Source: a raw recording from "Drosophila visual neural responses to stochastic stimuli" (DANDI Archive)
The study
The authors image neurons of the motion-detection circuit in the optic lobe of living fruit flies during visual stimulation. They alter ion channel expression in single cell types to ask how the timing of inputs to the direction-selective T4 and T5 cells relates to the speed tuning of motion detection.

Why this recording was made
It is one of many, from control and manipulated flies; nobody chose it for what it shows, and it may be uneventful. This female carries RNAi against the calcium channel cacophony in Tm3, an excitatory medulla input to T4. Two-photon imaging (930 nm) of Tm3 axons with GCaMP6f, brighter when calcium rises. One grey fluorescence panel. The clip runs 0 to 59.69 s: 195 frames, each averaging 4 raw frames (3259-4038 of 11577), about 0.31 s apart at the stated 13 Hz (the series header says 3 Hz, taken to be an error). Averaging hides faster changes. Stimulus content and times and the scale are not stored. Frames appear already motion-corrected, which can leave jumps or black margins; bleaching is uncorrected; contrast is fixed, 1 px smoothing, enlarged 2x, orientation uncertain. Horizontal stripes or uniform flicker are probably stray stimulus light.

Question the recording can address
Does fluorescence in the Tm3 axons change during the clip, and if so where, when and how uniformly?

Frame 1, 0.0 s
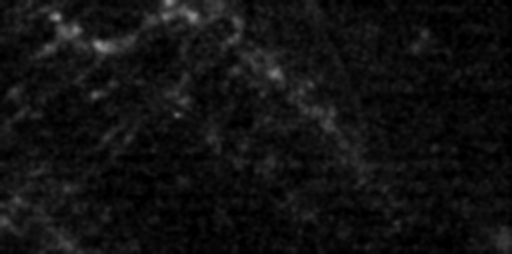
Tm3 neurons carry the ON (brightness-increment) signal through the fly's medulla. From other work, L1 releases glutamate, which inhibits its targets through chloride channels; a brightness increase hyperpolarises L1 and relieves that inhibition. GABA also shapes the Tm3 response, and Tm3 still responds when it alone loses the glutamate-gated channel, so its ON signal arises across several synapses (PMC6845231). When Tm3 depolarises, its axon opens voltage-gated calcium channels, mainly cacophony at Drosophila active zones, and releases acetylcholine onto T4 dendrites in medulla layer 10. Because each Tm3 samples a small patch of visual space, neighbouring terminals form a retinotopic row. T4 compares Tm3 and Mi1 excitation with differently timed inputs to detect direction. Here RNAi should reduce cacophony in Tm3, so the recording asks what calcium signals its axons still produce; the degree of knockdown cannot be seen.

The axons now show mostly low GCaMP6f fluorescence. Swellings along a curved, descending band, probably the terminal layer, carry the strongest signal, while fainter oblique streaks beneath it are probably neurites. The stretch of band in the close-up is barely above background. This unevenness need not mean different activity: indicator expression, resting calcium and how much of each terminal lies in the focal plane could all produce it. One frame cannot separate rest from a weak response, so it serves only as a baseline for this clip.

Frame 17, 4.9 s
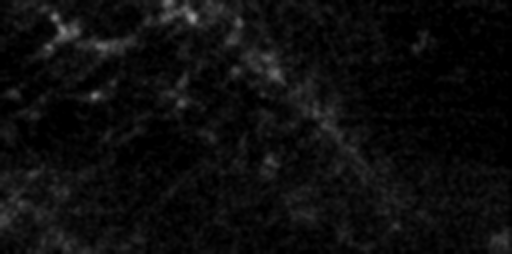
Two groups of Tm3 terminals probably take up calcium briefly, at different moments, while the lower band stays at rest. Both far upper clusters flare together at 3.1 s, roughly doubling within one 0.3 s frame until part of the signal saturates, and most of that gain is gone within two frames. The group at the top of the band rises separately, near 2.2 s and again at 3.4-3.7 s, and is back at its starting level by 4.0 s. Neighbouring terminals therefore do not share one time course, as expected if their cells view different patches of space or receive different local input.

The outlines hardly change, the clusters double together, and the rest of the row keeps its brightness, so photon noise or movement through the focal plane is a poor explanation. The fall over several tenths of a second suits GCaMP6f after a short burst. The surrounding dark tissue stays steady throughout, with no sign of a change in stray light that would mark a stimulus. The silence of the lower band cannot be credited to cacophony knockdown: those cells may simply not be driven, and there is no control here.

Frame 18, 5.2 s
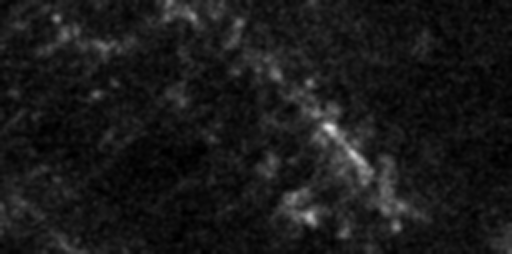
A group of Tm3 axons has probably just taken up calcium: within one 0.3 s frame, GCaMP6f fluorescence jumps along the lower terminal band, well beyond that band's earlier flicker. A thin, straight process, only a faint trace at 4.9 s, lights along its length, as do swellings beside and below it. The upper clusters do not join in, and some dim, so the rise is confined to part of the retinotopic row. That would fit depolarisation of Tm3 cells viewing one region of space, perhaps by local brightening, although the stimulus is unknown.

The dark tissue, steady for the first five seconds, also lifts in this frame. This is probably stray light from a change on the screen, which would make the axonal rise a visual response; but the process gains more than ten times as much, so stray light cannot itself be the signal. Terminals in the middle of the row keep their brightness and nothing shifts sideways by any appreciable amount, which speaks against tissue tilting into focus. If this is calcium, knockdown has not abolished axonal signals; residual cacophony, other calcium channels or internal stores could supply them.

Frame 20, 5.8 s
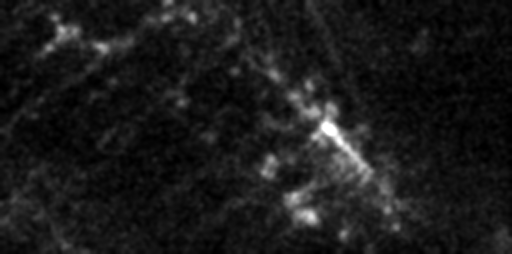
The Tm3 process that lit at 5.2 s keeps brightening, most strongly in the swelling at its upper end, which grows step by step until it saturates the display at 5.8 s. If this is calcium, entry must still be outpacing removal: GCaMP6f rises within about a tenth of a second, so one brief burst would already be fading. The swelling could be a varicosity, where other synapses concentrate calcium channels. The process now stands about ten times above its resting signal once background is removed.

The two cell groups begin to differ less sharply: the far upper clusters, dimmed at 5.2 s, are back within their usual range. Thin neurites, previously faint or unseen, appear above the band. They run toward the lit stretch, so they are probably incoming axons of the active cells filling with calcium, and they gain more than the background does. The patch beyond the process's lower tip fades, so terminals in this group do not follow one time course. The terminals in the middle of the row and at its top stay near their earlier level, and landmarks stay in place. Movement through the focal plane would hardly raise one group about tenfold and spare its neighbours, so local calcium entry remains the better reading. The dark tissue is still above its resting level, as if the changed stray light continues.

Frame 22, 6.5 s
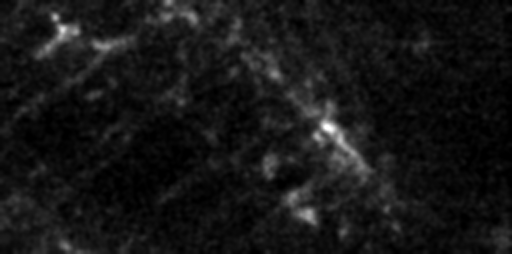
The lit Tm3 process is now losing signal, as it would if calcium entry had dropped below removal by pumps, exchangers and buffers. The shaft and most neighbouring swellings dim by 6.2 s, whereas the swelling at the upper end shrinks clearly only by 6.5 s and stays brightest. A varicosity has less membrane for its volume than a thin neurite and so can clear calcium more slowly, but this swelling was saturated at 5.8 s, which would hide an early decline.

The Tm3 axons do not fade together. The far upper clusters strengthen as the lower band falls, the farthest one reaching about two and a half times its low point at 5.2 s, and the neurite beneath it brightens with it. A joint rise in a cluster and its neurite would fit calcium entering another cell, driven later than the lower group. The thin neurites above the band remain raised. The dark tissue has dropped back by 6.2 s, so the fall may begin because the excitation ended, although nothing reports the stimulus itself. The rate of fall combines calcium clearance with any remaining entry, and it cannot be linked to cacophony knockdown without controls.

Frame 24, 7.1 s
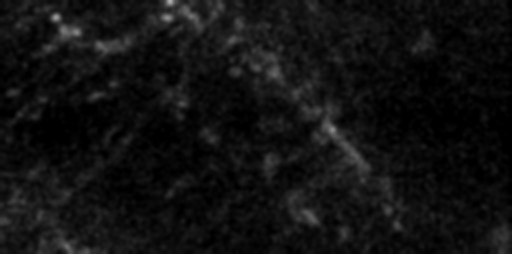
The Tm3 process is returning toward its resting signal, as expected if calcium extrusion and buffering now outpace entry. Its upper swelling dims in two steps, at 6.8 and 7.1 s, and ends only modestly brighter than the shaft, which stays in place as a thin straight line. The swellings beside and below it fade too. Spread over more than a second since 5.8 s, this fall is slower than GCaMP6f's own decay, so if it is calcium, entry probably tapered rather than stopping at once.

The far upper clusters, which had strengthened until 6.5 s, drop back within one frame at 6.8 s, together with the neurite beneath them, so their extra calcium was short-lived. The decline is still not uniform: neighbouring beads at the top of the band keep their level, as they have throughout this episode, and the long neurite beneath the upper cluster breaks into short segments as its signal approaches the noise. Neither the top group nor the middle of the row takes part in the rise or the fall, which keeps the activity local. The lower process is still about three times its resting level, so clearance or a weak remaining drive is not finished.

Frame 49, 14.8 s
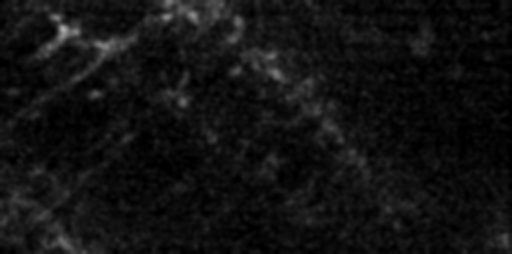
Some upper Tm3 terminals probably take up calcium briefly near 13.5 s. The two far upper clusters and the group at the top of the band brighten together within one frame, the top group and one cluster about twofold, keep nearly the same outlines, and are much weaker again by 14.2-14.8 s, while the lower band stays dim. The restriction to neighbouring terminals would fit input from one part of visual space, and the fall over a few tenths of a second suits a short burst reported by GCaMP6f.

The lower process fades in small, uneven steps and reaches its resting level only near 10.2 s, so weak excitation probably lingered until then. The dark tissue changes its behaviour at about the same time: it jumps from frame to frame between 5 and 10 s, then settles to the steady, finely striped level seen before 5 s. If this is stray stimulus light, the lower cells were active during a changing screen and rest once it is steady, whereas the upper flare falls within the steady spell and has no trigger in that light. A thin neurite, probably an axon, joins one upper swelling and is longest at 14.8 s as the swelling dims; a small change of focus could show more of it. If the 13.5 s rise is calcium, knockdown leaves some axonal signalling; its size cannot be judged without controls.

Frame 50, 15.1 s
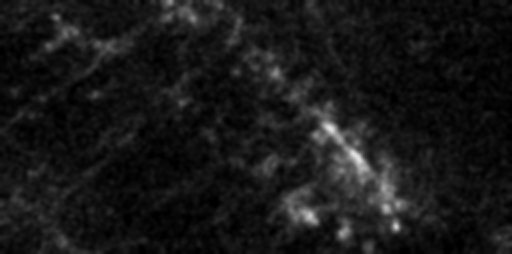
The Tm3 axons of the lower terminal band have probably taken up calcium again, and abruptly: within one 0.3 s frame, what looks like the same straight process lights along its length, together with the beads at its lower end and a separate cluster beneath. The dark tissue outside the band lifts in the same frame, as it did at 5.2 s, but by far too little to explain the signal.

This second sharp rise at the same place comes about 10 s after the first, and both begin as the stray light starts to change after about five steady seconds. Near-simultaneous lighting of neighbouring terminals would fit shared visual drive to cells viewing one region, probably a repeated stimulus, though two events do not establish a rhythm.

The far upper clusters dim at the same moment by about a third, as some did at 5.2 s, and a faint neurite appears above the band. Those cells could be losing excitation or receiving inhibition while the lower cells are driven; Tm3 has GABAergic inputs such as C2 (PMC6845231). A tilt through focus could also brighten one end and dim the other, but the terminals between them, and the top group, hold nearly the same brightness.

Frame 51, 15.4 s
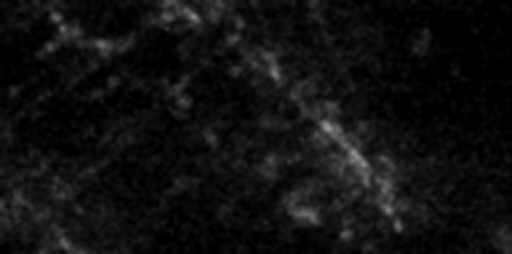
The Tm3 axons of the lower band lose part of their signal at once, as if excitation dropped and pumps, exchangers and buffers outpaced calcium entry. The straight process dims along its whole length within one frame, by nearly half, together with its lower beads and the separate cluster beneath, yet most keep their positions and the process stays well above its level at 14.8 s. Such a fast, shared fall fits GCaMP6f's decay of several tenths of a second, but one frame cannot tell the end of a burst from a pause. The first episode behaved differently, building for about 0.6 s before it fell, so if both are calcium the drive differed in timing.

The dark tissue also drops back in this frame. If that reports the screen becoming darker, the axons may be following the brightness their cells see, as ON cells should. The far upper clusters do not recover as the lower band falls; the farthest one dims further and the thin neurite beneath it is lost from view, so the two ends of the row are not simply exchanging brightness. One bead beside the process's lower end nearly disappears, which small movement could add to. The quick fall cannot be attributed to cacophony loss without controls.

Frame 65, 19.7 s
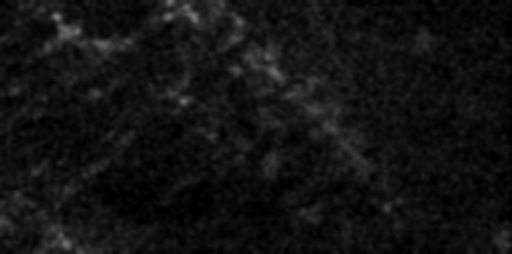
The Tm3 axons of the lower band probably receive more than one pulse of calcium before settling near rest. The straight process, its lower beads and the separate cluster beneath all brighten again by 15.7-16.0 s, so the fall at 15.4 s was a pause rather than the end. They are much dimmer by 16.9 s, partly recover at 17.5-18.2 s, and by 19.7 s the process is only a faint trace.

Fluctuating excitation would produce such unequal peaks, with extrusion and buffering lowering calcium between them. The dark tissue fluctuates too, brighter at 15.7 and 18.2 s and darker at 15.4 and 16.6 s, broadly in step with the lower band. Its changes are far too small to create the axonal signal, so this pairing suggests that the axons follow the changing screen, as ON cells would if brighter moments excite them. The far upper clusters and the small beads beneath them remain dimmer than before 15 s, as if those cells were suppressed or undriven meanwhile.

Oblique neurites below the band still come and go, so slight movement is not excluded, but structures in the middle of the row keep their brightness. If these are calcium pulses, the knockdown leaves repeated axonal signalling possible, but whether they are weakened is unknown.

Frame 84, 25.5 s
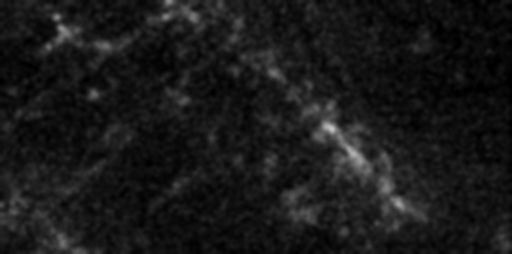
Two groups of Tm3 terminals probably take up calcium at different times. A far upper cluster climbs from 21.5 s, saturates the display from 21.8 to 23.1 s with its peak near 22.5 s, and is near its earlier level by 23.7 s. The neighbouring swelling peaks with it, and the neurite beneath them lights along its length at 22.2-22.5 s, so the axon probably shares the calcium rise. The bead just above peaks about 0.6 s later. They keep their outlines while the rest of the row barely changes, which stray light or tissue drift would hardly produce. Local excitation of cells viewing one patch would fit, and it falls while the dark tissue is steady.

The lower band lies almost dark until 24.6 s and starts to light by 25.2 s; by 25.5 s its straight process, lower beads and the cluster beneath are bright as the stray light begins to jump again. Rises there near 5, 15 and 25 s suggest a roughly 10 s repeat, probably a cyclic stimulus with about five changing and five steady seconds. Small beads beneath the upper clusters, which had brightened during the steady spell, dim by nearly half at this onset, so the two ends again respond in opposite directions. If calcium, Tm3 axons still signal strongly despite the RNAi, though possibly less than controls.

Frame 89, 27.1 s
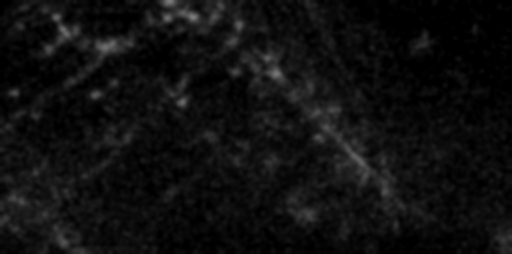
The Tm3 axons of the lower band hold their signal for about 0.7 s and then lose it, as they would if calcium entry kept pace with extrusion and buffering and then tapered off. The straight process and its lower beads stay bright through 26.2 s and dim together from 26.5 s. By 27.1 s the beads have lost more than half of their rise and the process is a weak, thin line, while the cluster beneath has faded much less. This resembles the earlier plateau-and-fade episodes, so a shared, repeated excitatory drive remains plausible.

The peak is lower than at 5.8 or 15.1 s, although the same structures respond, so the drive or the response varies between repeats. The far upper clusters stay at their lowest level of the past several seconds, as in the earlier episodes, which would suit inhibition or lost excitation there while the lower cells are active. They and faint threads above the band look crisper at 27.1 s as the background darkens; a small change of focus could contribute, but the lower decline is already well under way by then. The decay time says little about cacophony loss, because continued entry and clearance cannot be separated.

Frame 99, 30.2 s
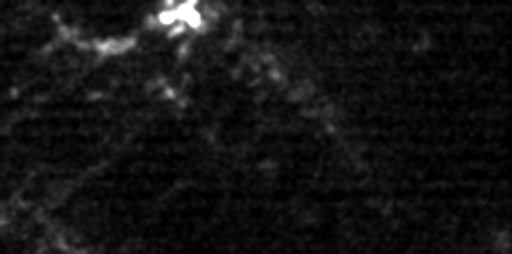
The Tm3 terminals at the top of the band are probably taking up calcium strongly, with entry outpacing extrusion for more than a second. They are dim at 28.0 s, slightly stronger at 28.6 s, partly saturated by 29.2 s and broadly saturated at 30.2 s, so their true peak is hidden. Both far upper clusters brighten with them at 29.2 s, but the farthest one is already fading by 29.5 s while its neighbour stays raised. Neighbouring terminals thus share an onset but not a time course, as they might if their cells view different parts of a changing stimulus.

The lower band continues its own decline: its straight process falls unevenly from 27.4 s, shows as a thin line at 28.6 s, and is at rest by 29.5 s. The upper rise therefore starts while the lower cells are still clearing calcium, and the two are not a simple exchange. The dark tissue stays raised until about 29.5 s and then returns to the steady, striped level; the faint stripes at 30.2 s are far too weak to explain the signal. A second bead beneath the top group also brightens and overtakes its neighbour, probably as part of the same local activity. If this is calcium, strong axonal signals persist despite the RNAi, though without controls any reduction remains unknown.

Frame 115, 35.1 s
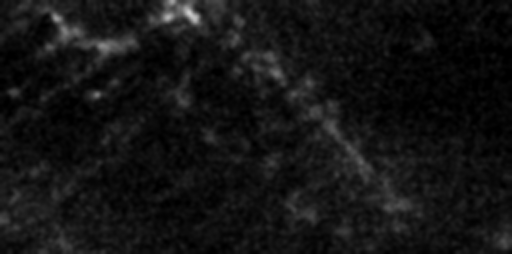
The Tm3 terminals at the top of the band hold raised calcium for several seconds before clearing it, if their signal is calcium. They stay broadly saturated through 32.0 s, shrink with small recoveries until 34.5 s, and by 35.1 s are only moderately bright. GCaMP6f decays far faster, so entry probably continued or repeated. Elsewhere, Tm3 responds transiently to a steady light step (PMC6845231), making one brief ON step a poor explanation; changing or repeated drive would prolong the signal.

Both far upper clusters flare on top of this plateau at 32.0-32.3 s. The nearer one saturates and exceeds its own flare at 22.5 s, and both are back near their earlier level within about a second. This comes about 10 s after the previous flare, again while the dark tissue is steady.

The lower band stays at rest until its straight process, lower beads and the cluster beneath light within one frame at 35.1 s, as the stray light begins to change. This fourth rise strengthens the roughly 10 s repeat, but the process reaches only about three times its resting level, far less than before. The top terminals showed no comparable plateau a cycle earlier, so cells do not share one pattern.

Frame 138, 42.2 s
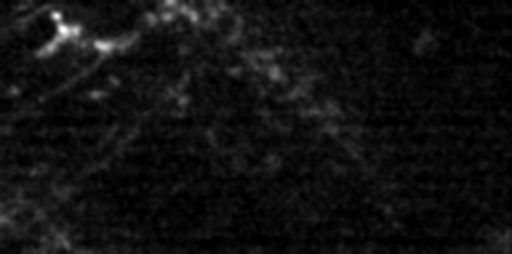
The far upper Tm3 terminals have probably taken up calcium again while the lower band has returned near rest. The lower axons keep a weak, pulsing signal, with peaks at 36.3 and 36.9 s that are strongest in the beads at the process's lower end, then fade until little remains by 40.0 s, as if excitation waned and extrusion caught up. At 35.7 s the tissue jumps bodily for a single frame, so the dip there is partly movement. Both far upper clusters are dim through 39.7 s, begin to rise at 40.6-40.9 s and are bright at 42.2 s, on similar outlines, together with the bead just above them. Isolated beads just beneath barely change, so local calcium entry explains this better than a focal shift.

With the flares near 3.1, 13.5, 22.5 and 32.3 s, these clusters also repeat about every 10 s, each time in the steady-light spell and several seconds after the lower band. A recurring stimulus reaching different retinotopic positions at different times would fit, as would release from suppression once the changing light stops. The top group, however, shows no second plateau; it finishes its slow decline by about 38.8 s.

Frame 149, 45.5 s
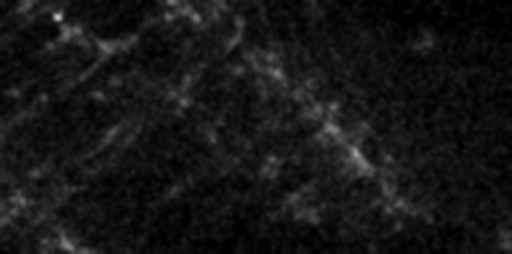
The far upper Tm3 terminals keep taking up calcium for another second or so and then clear it, and only afterwards does the lower band light again. The farther cluster and the bead above it peak at 43.1 s, when both clusters are strongly lit. The clusters then decline unevenly from 43.4 s, whereas the bead stays near its peak until 44.6 s and loses about half of its signal by 45.2-45.5 s. Terminals so close together thus clear at different rates or lose their drive at different times.

The lower band stays weak through 44.9 s. It begins to light at 45.2 s, and by 45.5 s its straight process, lower beads and the cluster beneath are clear, a fifth rise on the roughly 10 s schedule and again as the stray light starts to jump. Because the upper decline starts well before this rise, a single tilt of the tissue cannot link the two ends; separate drive to different parts of the retinotopic row is more likely. The neurite below one cluster is fainter while its swelling peaks and clearer later, so a small change of focus may add to its appearance. Repeated signals despite the RNAi still say nothing about how far they are reduced.

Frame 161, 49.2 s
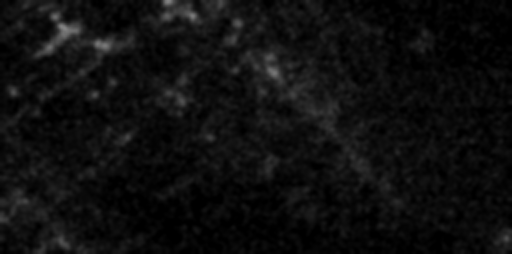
The Tm3 axons of the lower band reach a peak and then lose their signal gradually, as if excitation wanes and calcium extrusion slowly gets ahead. The straight process is brightest at 45.8 s, drops by about a third in the next frame, stays at roughly three times its resting level until 47.4 s, and is barely a trace by 49.2 s. Its lower beads and the cluster beneath fade over the same period, the cluster returning close to rest by 49.2 s. A decline this much longer than GCaMP6f's own decay points to tapering or repeated entry, and sharing it across separate structures fits common drive. The dark tissue keeps jumping through this interval, so the screen was probably still changing while the response waned; adaptation in the pathway or a change in stimulus content could each lower the drive.

The far upper clusters stay low, near half of the level they held just before 45 s, then one strengthens slightly at 49.2 s, within its usual flicker. Its outline stretches and the long neurite nearby becomes continuous, which a slight change of focus could produce. The top of the band keeps a bright bead, so the decline is not uniform bleaching.

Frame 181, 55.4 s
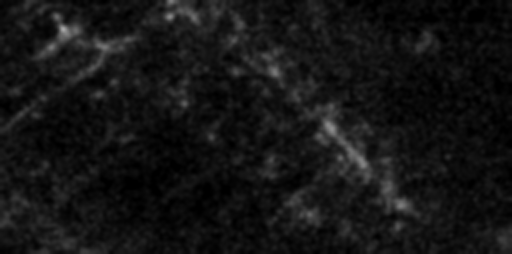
The Tm3 axons of the lower band rest for about five seconds and then probably take up calcium again, a sixth rise on the roughly 10 s schedule. The straight process is almost lost in background from 50.2 to 54.8 s; by 55.4 s it is lit along its length, with its lower beads and the cluster beneath. The rest matches the steady spell of stray light and the rise its next change, which strengthens the case for cyclic visual drive. The earlier peaks fell from about ten times rest in the first episode to about three in the fourth and partly recovered in the fifth, while unresponsive structures kept their brightness; the response thus varies without general bleaching, and cacophony loss could still weaken it.

The far upper terminals do not repeat their earlier flares: their clusters stay modest around 52-53 s, and one core brightens only slightly at 54.2-54.5 s. They had flared in each earlier steady spell, so their drive probably varies between cycles.

Small beads beneath them brighten near 53 s and fade as the lower band lights, as they did at earlier onsets. This recurrent opposition fits suppression of some cells while others are excited. The long neurite nearby sharpens at 55.4 s, so a slight focal change may accompany it.

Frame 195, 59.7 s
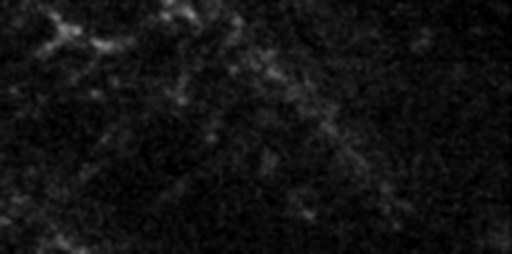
The Tm3 axons of the lower band take up calcium in at least two pulses before returning near rest, if their signal is calcium. The straight process dips slightly at 56.0 s, then peaks at 56.6-56.9 s, the latest signal mostly at its upper end, as the cluster beneath brightens. The beads at its lower end have already begun to weaken, so neighbouring terminals do not follow one time course. The dark tissue dims at 56.0 s and brightens from 56.3 s, in step with these pulses. By 57.5 s the process is faint and blurred while oblique neurites sharpen below, so a brief focal change may have deepened that fall. It re-emerges as a clear thin line at 57.8 s and is only a trace at 59.7 s.

The far upper clusters strengthen modestly from 57.8 s, after the lower band fades, but do not flare.

Over the clip, the lower band's six rises, roughly 10 s apart and each beginning as the stray light starts to change, best fit cyclic visual drive. Upper terminals vary more between cycles and mostly flare between these periods. Tm3 axons thus probably keep calcium signals despite the RNAi, but how much cacophony loss weakens or slows them needs controls under the same stimulus.

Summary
Tm3 neurons carry brightness-increment signals through the medulla. From other work, depolarisation opens calcium channels, mainly cacophony, in their terminals, which release acetylcholine onto T4. This female carries cacophony RNAi in Tm3, and GCaMP6f reports the axonal calcium that remains.

The lower terminal band brightened six times, from about 5.2, 15.1, 25.2, 35.1, 45.2 and 55.4 s. Each time a straight process, its lower beads and a cluster beneath lit nearly together, then faded over one to several seconds, often in unequal pulses. The process peaked between about three times (fourth episode) and ten times (first) its resting level. The dark tissue alternates too: about five steady seconds, then five in which it jumps from frame to frame, probably stray stimulus light. Every lower rise begins as the jumping starts. The far upper terminals flared at 3.1, 13.5, 22.5, 32.3 and 43.1 s, all in steady spells, and briefly at 29.2 s, but hardly changed near 54 s. The top group stayed high from about 29 to 34.5 s, once only. By 59.7 s most terminals were near their starting level. Cyclic visual drive followed by calcium extrusion fits best; movement distorted single frames.

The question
Partly answered. Fluorescence clearly changes, and not uniformly. The lower band is lit at 7.1 s but at rest at 0.0 and 42.2 s, whereas the far upper terminals are bright at 42.2 s and modest at 7.1 and 59.7 s. The top group dominates near 30.2 s. Stray light is too weak and too even to create these patterns, but it serves as a clock: within the changing periods, the lower process brightens and dims with it from frame to frame, while unresponsive terminals do not. These terminals also keep their brightness across the cycle and shift sideways by less than one pixel apart from one frame, so drift cannot explain the lower rises. They are therefore probably visual responses, although no stimulus record confirms it. Control flies in the same dataset show equally local and larger or longer flares under stimuli that were not matched, so the movie cannot show what cacophony knockdown changed.

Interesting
1. The lower band repeats about every 10 s, in step with stray light, and its peaks vary about fourfold. I am confident of the recurrence and fairly confident of a visual, calcium-based cause; whether the variation reflects stimulus content or adaptation is open. Aligning the full recording to stimulus times, with a calcium-insensitive red marker to track focus, would test both.

2. The upper terminals do the opposite: some dim at each lower rise, and they flare mostly in the steady spells, two to three and a half seconds in. They may be suppressed, perhaps through GABAergic input, while the lower cells are driven, or simply view another part of the screen. I am fairly sure of the opposition, unsure of its cause. Mapping receptive fields with local flashes, with and without blocking GABA receptors, would test it.

3. The top terminals stay bright for about five seconds, far longer than GCaMP6f decay, suggesting continued or repeated calcium entry, possibly through residual cacophony, other channels or internal stores. A control fly also shows a flare of several seconds, so such length is not by itself a sign of knockdown. The signal is clear; its source is a guess. Controlled light steps in control and knockdown flies, then blocking other channels or store release, would test this.

